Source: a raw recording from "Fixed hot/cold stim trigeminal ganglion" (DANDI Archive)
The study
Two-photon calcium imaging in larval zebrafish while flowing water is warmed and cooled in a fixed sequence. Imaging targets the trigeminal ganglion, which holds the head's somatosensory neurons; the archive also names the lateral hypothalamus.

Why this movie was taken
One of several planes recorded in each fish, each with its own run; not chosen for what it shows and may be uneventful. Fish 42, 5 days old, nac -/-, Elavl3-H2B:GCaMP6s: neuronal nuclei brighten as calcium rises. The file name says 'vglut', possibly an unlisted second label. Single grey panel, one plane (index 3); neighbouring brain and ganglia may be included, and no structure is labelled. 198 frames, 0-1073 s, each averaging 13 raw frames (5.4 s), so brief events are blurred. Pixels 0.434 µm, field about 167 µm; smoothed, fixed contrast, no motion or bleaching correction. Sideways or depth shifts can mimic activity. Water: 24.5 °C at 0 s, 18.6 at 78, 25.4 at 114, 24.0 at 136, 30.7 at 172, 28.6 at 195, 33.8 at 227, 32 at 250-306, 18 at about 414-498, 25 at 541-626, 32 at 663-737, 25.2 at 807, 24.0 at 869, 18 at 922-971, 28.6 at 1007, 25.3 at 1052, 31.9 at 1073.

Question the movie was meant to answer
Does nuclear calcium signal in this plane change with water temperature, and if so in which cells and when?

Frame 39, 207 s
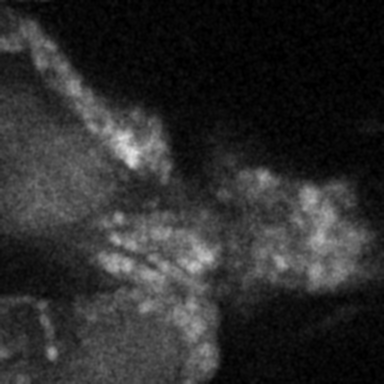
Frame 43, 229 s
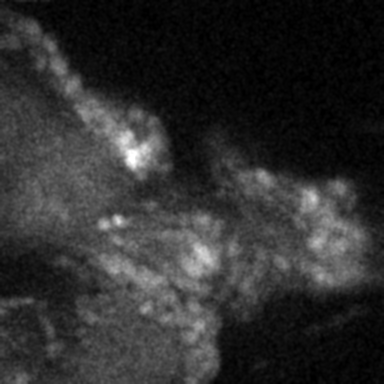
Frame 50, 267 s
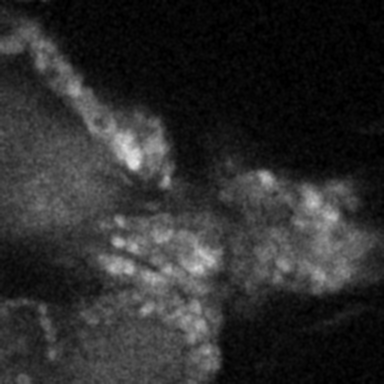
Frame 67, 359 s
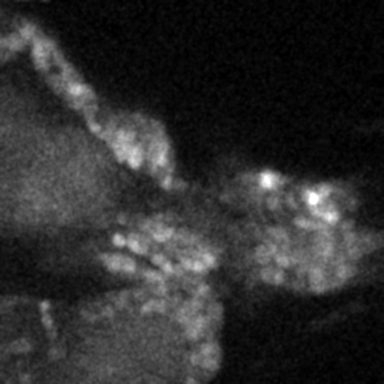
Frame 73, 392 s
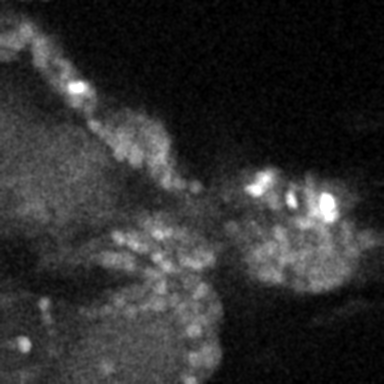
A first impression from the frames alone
A fixed set of ganglion neurons fires briefly near each warm peak, with a partial flare at only about 27.5 °C during the fastest warming. Seen: the same sites flare at 180, 223, 664 and 681 s, at or above 30 °C, and fade within one or two averaged frames although the water stays warm. Two of them flare at 1002 s, near 27.5 °C, while the water warms at about 0.4 °C/s. Neighbours do not dim in exchange. Inference: these cells may combine temperature with its rate of change, so that fast warming lowers the temperature at which they fire. Known: H2B-GCaMP6s is slow, so such short flares imply very brief spiking.

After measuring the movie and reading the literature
Heat-linked bursts shared by head sensory cells
In two of three young zebrafish, a patch of cells in a head sensory ganglion brightened together in short, irregular bursts, mostly in warm water and sometimes while the water was steady or cooling; what triggers the bursts was not tested.

The trigger of these bursts is untested: there is no tail record, and the available movement proxy was not significant in any of six movies.

What is seen is narrower than the first reader's account but largely agrees with it. In the main movie three sites in the ganglion mass, A, B and C, brighten together in 4 of 4 reported flares (z 11-20), usually for one 5.4 s frame. The brain-facing site E passes z 5 in only 1 of those 4. At 1002 s A and E flare without B and C, while the field is shifting.

The reader proposed that the cells combine temperature with its rate. Two of the four flares count clearly against this: at 180 s the water was cooling, and at 681 s it had been steady for about 17 s. The other two followed warming within seconds and do not discriminate.

Fish 81 gives the clearest counter-case. Eight measuring spots burst together at 691, 702 and 724 s with recorded water at 31.2-31.3 C. Some spots are 6-10 px (3-4 um) apart and may share a nucleus, they were chosen from burst frames, and some peaks clip at display white, so the correlation of 0.92 is inflated. Well-separated spots nonetheless share most bursts, though not all.

Across four movies from two fish, 36 of 46 group-burst frames lie at or above 29.5 C. There, 10/42 rising, 22/122 flat and 4/46 falling frames carry bursts: warming helps and is not required. Fish 98 is at chance, plane 5 is weak, and plane 4 shows all its named sites together once.

Plane 0 speaks for sensitivity to change. It bursts at 23-25 C only while warming (5/16 rising frames at 23-29 C; 0/52 flat or falling at 23-27 C), and in 6 of 7 ramps the first burst comes 4-6 C above the start. But this is one movie of four, and equal peak rates give first bursts at 23.7 and 31.4 C.

My preferred reading, at about 50%, is a common event made likelier by warmth and warming, such as swimming that excites touch or lateral-line afferents. Swimming is known to depend on temperature change (PMC12151342). Phasic heat afferents remain possible. The nearest opened paper reports unexplained strong trigeminal transients (PMC10423815); the link to warmth and co-occurrence is what is left as new.

Averaging 13 raw frames could make separate events within 5.4 s look simultaneous, hides brief movement and mixes depths during a shift. One plane cannot exclude depth change, and smoothing spreads light between neighbours. It would not easily create repeated one-signed flares at separated sites. Whether the cells are trigeminal or anterior lateral line is not shown. Raw-rate imaging with tail tracking, then paralysis, would decide.

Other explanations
1) Phasic heat-sensitive afferents with a hot threshold, perhaps with unrecorded skin-temperature fluctuation (about 25%). For: main movie 5/5 and plane 4 6/6 group-burst frames are >=29.5 C. Against: repeated bursts on fish 81's recorded plateau; plane 0 bursts at 23.4-25.3 C.
2) Temperature combined with its change, the reader's idea, or an adapting response to the size of a warming step (about 15%). For: plane 0 bursts in 5/16 rising frames at 23-29 C and 0/52 flat or falling at 23-27 C; the first burst comes 4-6 C above the start of the ramp in 6 of 7 plane-0 ramps (post hoc arithmetic from a check and the record, not tested). Pooled warm rate is higher rising (24%) than falling (9%). Main flares 42 and 123 follow warming. Against: the 5/66 rising low-temperature frames all come from one movie; plane 0 ramps of equal peak rate (0.19 C/s) first burst at 23.7 and 31.4 C; the A,B,C group, plane 4 and fish 81 do not reach threshold on the two fastest ramps (the last is cut off by the end of the recording, and fish 81 is at +0.20 then); bursts also on flat and cooling water.
3) Spontaneous intrinsic or efferent-driven trigeminal transients (about 10% as the sole cause).
4) Depth or lateral shift (about 5% for the four main flares; about 20% for the 1002 s event).

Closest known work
Nearest, opened: PMC10423815, strong spontaneous calcium transients in larval trigeminal afferents, source unclear, intrinsic or efferent suggested. Same: strong transients unexplained by the applied stimulus. Left as new: their concentration in warm water and co-occurrence across sites, in 2 fish. PMC12151342 (opened): swimming depends on temperature derivative; no ganglion imaging. PMC10310322 (opened): brain-wide heat imaging with vglut2a-mCherry; says the trigeminal ganglion was not well covered. PMC5868122 (opened): dopaminergic fibres reach trigeminal and lateral-line ganglia; anatomy only. PMC6947483 (opened): efferents copy motor bursts and suppress trunk hair cells, the opposite sign. PMC5985529 (heat-evoked swimming circuit) and PMC3893356 (TRPV1 heat locomotion): tried, not in the open collection; the first may already hold trigeminal heat responses, so novelty is uncertain.

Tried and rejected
Temperature-times-rate coding: binned counts and first-burst temperature per ramp; not supported overall, but plane 0 speaks partly for it. Displacement as cause; unlikely for the four main flares, open for frame 185. Movement signature: inconclusive. Cell-count shuffle: in the main movie passes at 180, 228 and 245 s, but frames 123 and 126 (4 cells) fall below its level of 5, and the 245 s burst (8 cells, the largest) is not the named cluster and occurs during a drift. Automatic whole-field counter: mixes cold and warm cells, not used for conclusions. Synchrony with flare frames excluded: weak (0.24-0.42); not repeated in fish 81. Withdrawn from the first draft: 'all-or-none', 'eight nuclei', and 'none of the four flares follows warming'.

